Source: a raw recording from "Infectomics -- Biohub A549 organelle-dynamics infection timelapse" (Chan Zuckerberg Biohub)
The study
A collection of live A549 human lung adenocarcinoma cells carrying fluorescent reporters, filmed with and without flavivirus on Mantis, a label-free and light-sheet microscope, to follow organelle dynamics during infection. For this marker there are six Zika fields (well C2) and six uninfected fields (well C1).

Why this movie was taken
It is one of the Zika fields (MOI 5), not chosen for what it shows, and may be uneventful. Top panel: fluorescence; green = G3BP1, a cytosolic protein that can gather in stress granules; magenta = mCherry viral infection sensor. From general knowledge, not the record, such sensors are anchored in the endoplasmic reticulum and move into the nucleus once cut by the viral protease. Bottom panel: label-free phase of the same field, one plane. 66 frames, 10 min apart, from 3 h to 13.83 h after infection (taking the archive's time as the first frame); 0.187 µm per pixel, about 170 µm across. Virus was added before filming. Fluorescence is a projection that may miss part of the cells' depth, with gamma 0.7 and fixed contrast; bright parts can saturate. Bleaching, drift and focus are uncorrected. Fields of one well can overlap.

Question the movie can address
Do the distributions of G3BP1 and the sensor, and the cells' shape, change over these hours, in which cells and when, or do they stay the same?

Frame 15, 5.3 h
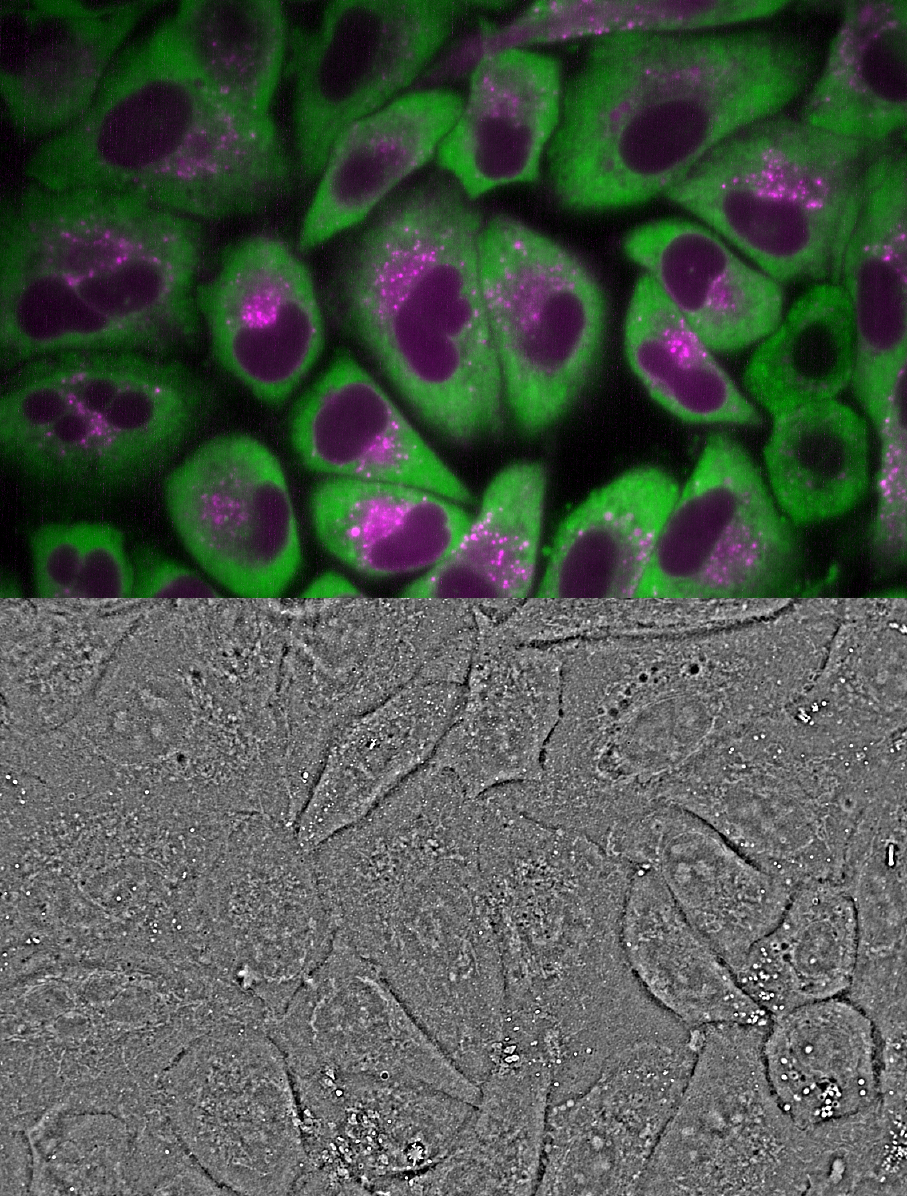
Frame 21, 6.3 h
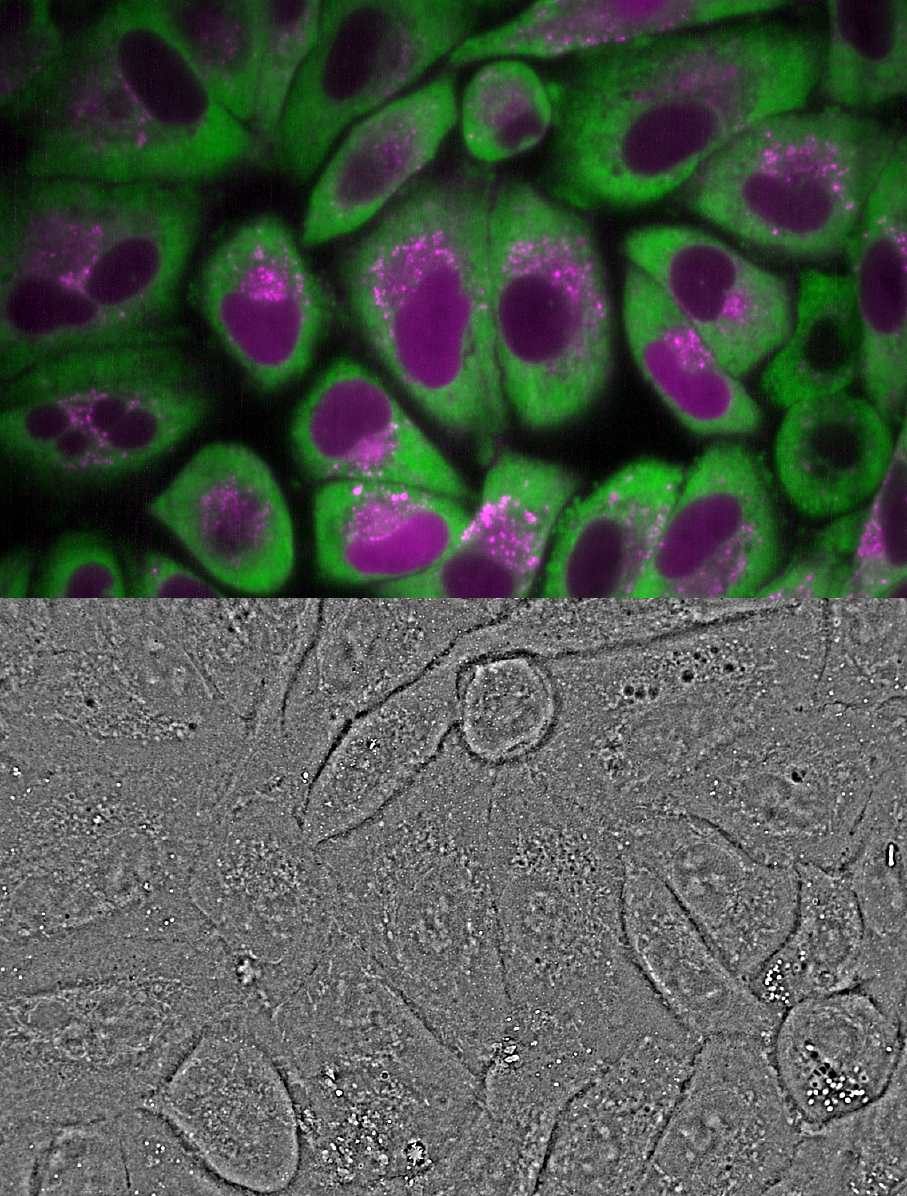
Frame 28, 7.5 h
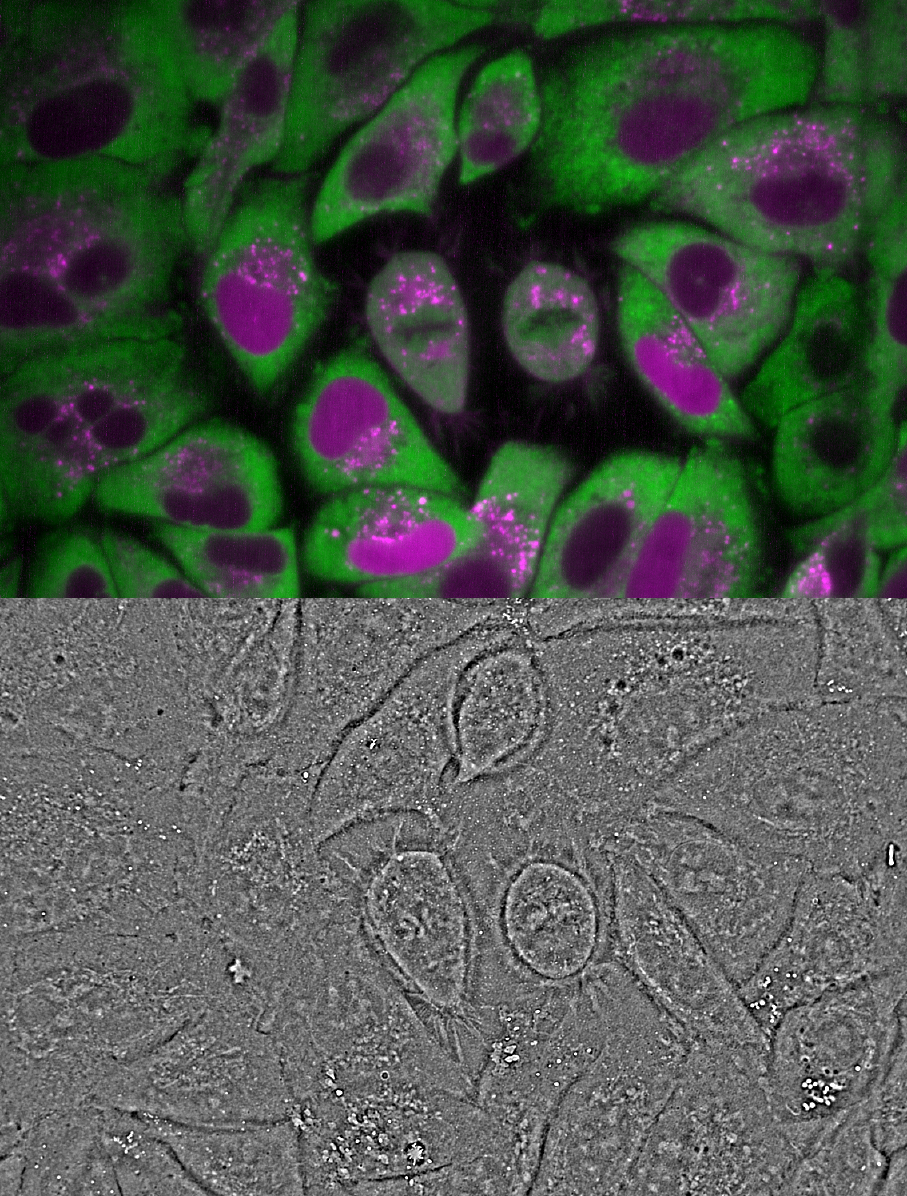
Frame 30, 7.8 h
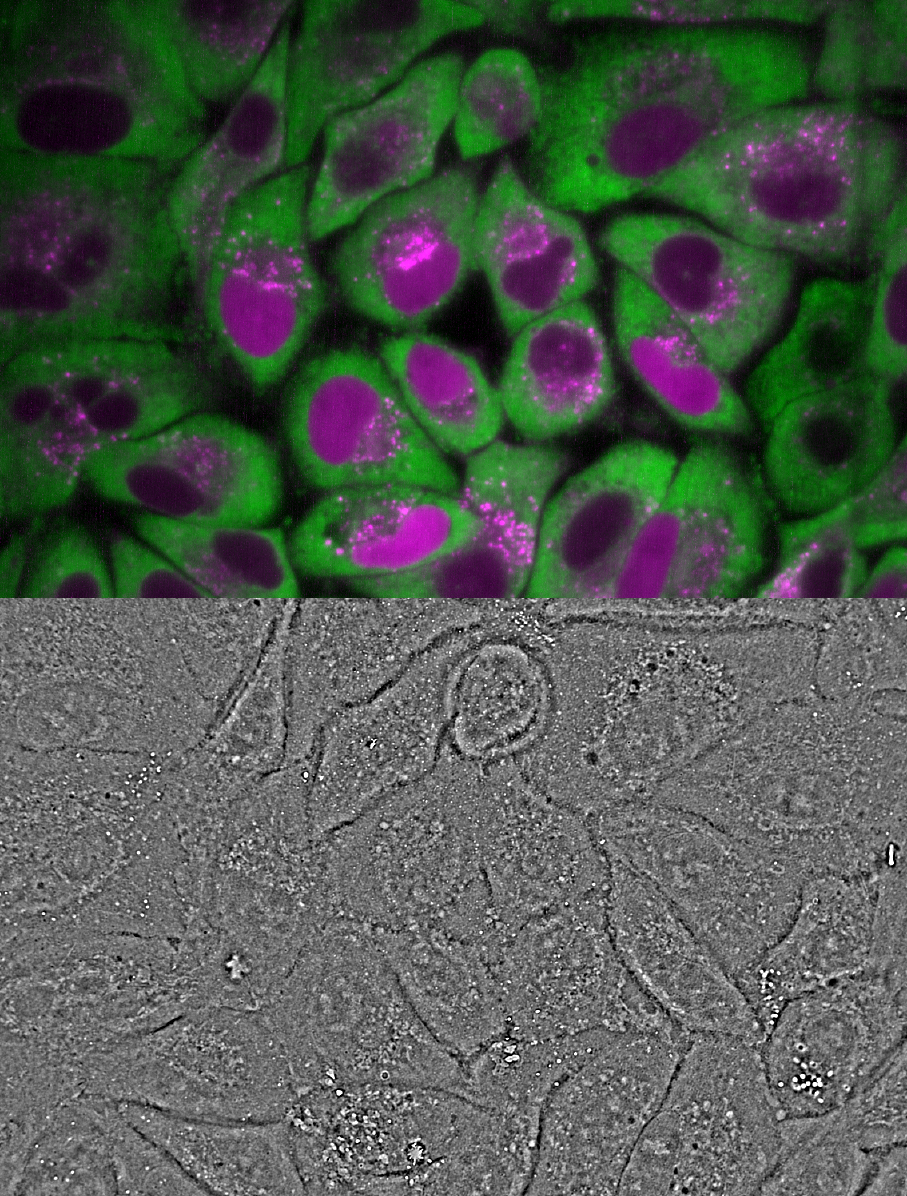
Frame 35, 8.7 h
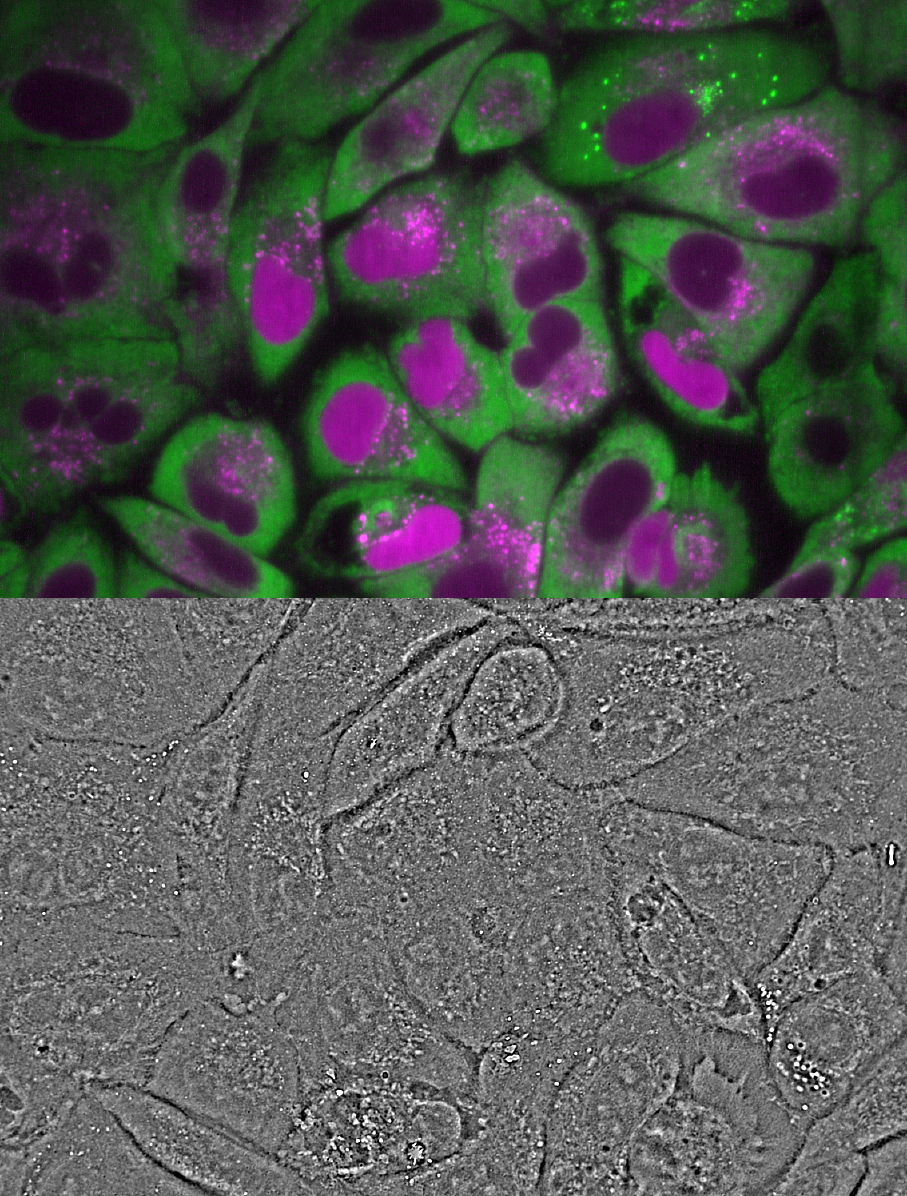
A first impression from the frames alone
Retraction or G3BP1 thinning follows bright nuclear mCherry in roughly the order the cells turned positive. Seen: nuclear mCherry becomes obvious at about 5.8-6.3 h in the lower-edge, lower sister-like, tall and left central cells, and nearer 6.7-7.0 h in the bright cell below the tall one. Retraction, cavities or loss of cytosolic G3BP1 then appear at about 8.0-8.2 h (lower-edge), 8.7 h (lower sister-like and lower-pair cells), 8.8-9.3 h (tall cell), 9.7 h (upper daughter) and 10.2-10.5 h (cell below). Neighbouring dim cells do not do this together. Inference: a cell-intrinsic delay of a few labelled hours may separate detectable cleavage from a cytoskeletal or adhesion collapse. The staggering argues against one shared disturbance. Few cells, hand-read onsets and an intervening mitosis in one lineage make this tentative.

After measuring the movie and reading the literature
Infected cells hollow out after sensor lights up
In Zika-infected lung cells, holes opened in the cytoplasm of 17 timed cells after the infection sensor began entering the nucleus, but the delay ran from about 20 minutes to 4 hours, and one of two sister cells with the same onset had not hollowed when filming stopped.

The ordering claim, as tested, is weak. In the main movie five of six listed cells could be timed; order of sensor onset and order of change agree roughly (rho 0.74), but P is 0.045-0.065 depending on the rule, and onsets span only three frames. Of two other Zika fields timed, one shows a weak trend and one none.

What happens to the cells is clearer. In those five cells the change is not mainly retraction: rounded holes free of G3BP1 open and merge, then G3BP1 looks dimmer and granules appear 0.3-1.3 h later. My numerical G3BP1 measure shows a clear fall in three of the five and almost none in the tall cell. The sixth cell rounds up and detaches.

Holes of this kind appear in four of four Zika fields viewed and were not seen in two of two uninfected fields. All Zika fields share one well, and an automatic counter failed, so the control comparison rests on eye.

Across three fields, 17 of 17 timed hollowing cells did so after their sensor began to rise by the own-baseline rule, 0.33-4.17 h later; one is reversed under fixed thresholds. They were picked as sensor-positive, so this does not show that the sensor is required. A cell with no visible nuclear sensor hollowed too.

Delay is not fixed. Field means run from 0.8 to 3.1 h. Of 21 positive cells used for timing, four gave no scored cavity, one of them uncertain. One sister pair hollowed 1.0 h apart. In another, the upper sister hollowed at 9.7 h while the lower, with the brightest nucleus measured, had not by 13.8 h.

The best reading is Zika vacuolar cytopathic effect after a variable delay. It is inferred: the membrane around the holes, the role of the protease and the death route were not tested and cannot be here. The projection could hide holes or mimic dimming, but is unlikely to make sharp, merging holes staggered between neighbours.

The record reports none of this. The nearest opened paper timed death after nuclear translocation in single Zika-infected A549 cells with a similar sensor, and abstracts describe Zika vacuoles in neural cells. What may be left is a cavity-then-granule order in some cells, with counterexamples, and one discordant sister pair.

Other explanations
1. Fixed cell-intrinsic delay from cleavage to collapse (about 8%). For: borderline ordering in main and a weak trend in other5. Against: one strongly discordant sister pair, field means from 0.8 to 3.1 h, no ordering in other2, cavities rather than collapse. Inhibitor test not possible.
2. Shared or field-level stress, or a well effect (about 9%). For: in other2 five events fall within 0.83 h whatever the sensor onset; infected and control cells come from one well each. Against: events spread over 2 h in main and 2.2 h in other5, beside unaffected cells.
3. Light or reporter toxicity (about 4%). Against: no cavities seen in controls in the same imaging. A cell with no visible nuclear sensor in other2 hollows at frames 44-46 and then shows granules; this argues against sensor toxicity, but also against the claim that only sensor-positive cells change.
4. Projection, focus or thickness (about 4%). The projection has unknown depth: thinning or rounding could mimic dim G3BP1, and cavities above or below the projected depth could be missed, including in the lower daughter. It is unlikely to make sharp merging holes staggered between neighbours. Cavities were not measured in phase.
Apoptosis also occurs, as a separate or later event: granule-bearing cell in other5 at frame 40, upper daughter at frames 58-60.

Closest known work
Nearest, PMC5850402 (opened, passages): A549 cells with a Zika NS2B-NS3-cleaved NLS-GFP reporter, MOI 10, live. It timed nuclear translocation to morphological death per cell: more than half dead within 16 h and about 80% by 40 h; few cells without translocation died. Same: cell line, virus, kind of sensor, per-cell delay. Differs: death seen in DIC rather than cavities, translocation first seen at 8-9.5 h, no G3BP1 or sisters in the passages read.
PMC9640912 (opened, passages): ER-anchored dengue reporter in U2OS, nuclear signal from about 8 h, ER expansion correlated with it. Differs: dengue; no cavities or death timing in the passages read.
Not opened, openings only: PMC9555206 (Zika-induced vacuoles as a paraptosis signature in neural progenitors), PMC7697661 (numerous vacuoles in infected neural progenitors), PMC7508361 (a caspase-independent effect in myoblasts).
From memory, a lead only: Monel et al. 2017, Zika vacuolation and paraptosis-like death; two searches did not return it.
Left as possibly new: cavity-then-granule order in some cells, and one discordant sister pair.

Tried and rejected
- Segmentation by red/green ratio: merged nuclei with puncta; replaced by a point tracker.
- Ring measure of G3BP1: does not mark visible cavities since gaps and neighbours enter it; it also fails to show dimming in the tall cell. The lower daughter's rise (1.86 to 3.13) is equally untrustworthy.
- Enclosed-hole counter: 0-6 per frame in Zika and control alike. It missed plainly visible cases, so it is no evidence either way; there is no quantitative control comparison, only viewing.
- Fixed onset thresholds: give delays from -4.17 to 6.83 h; own-baseline onset was preferred after seeing this, which is a choice made with the results in view.
- Tracks of v4 and w3 (other5) jump at times; w3 dropped, v4 kept. Baseline of x set by hand. The low cell of other2 could be timed at 26-28 rather than 31, which would shorten its 1.33 h delay.
- Not done: blind scoring, all twelve fields, timing in field_C_2_001000, rate of cavities in all dim cells, inhibitor test.

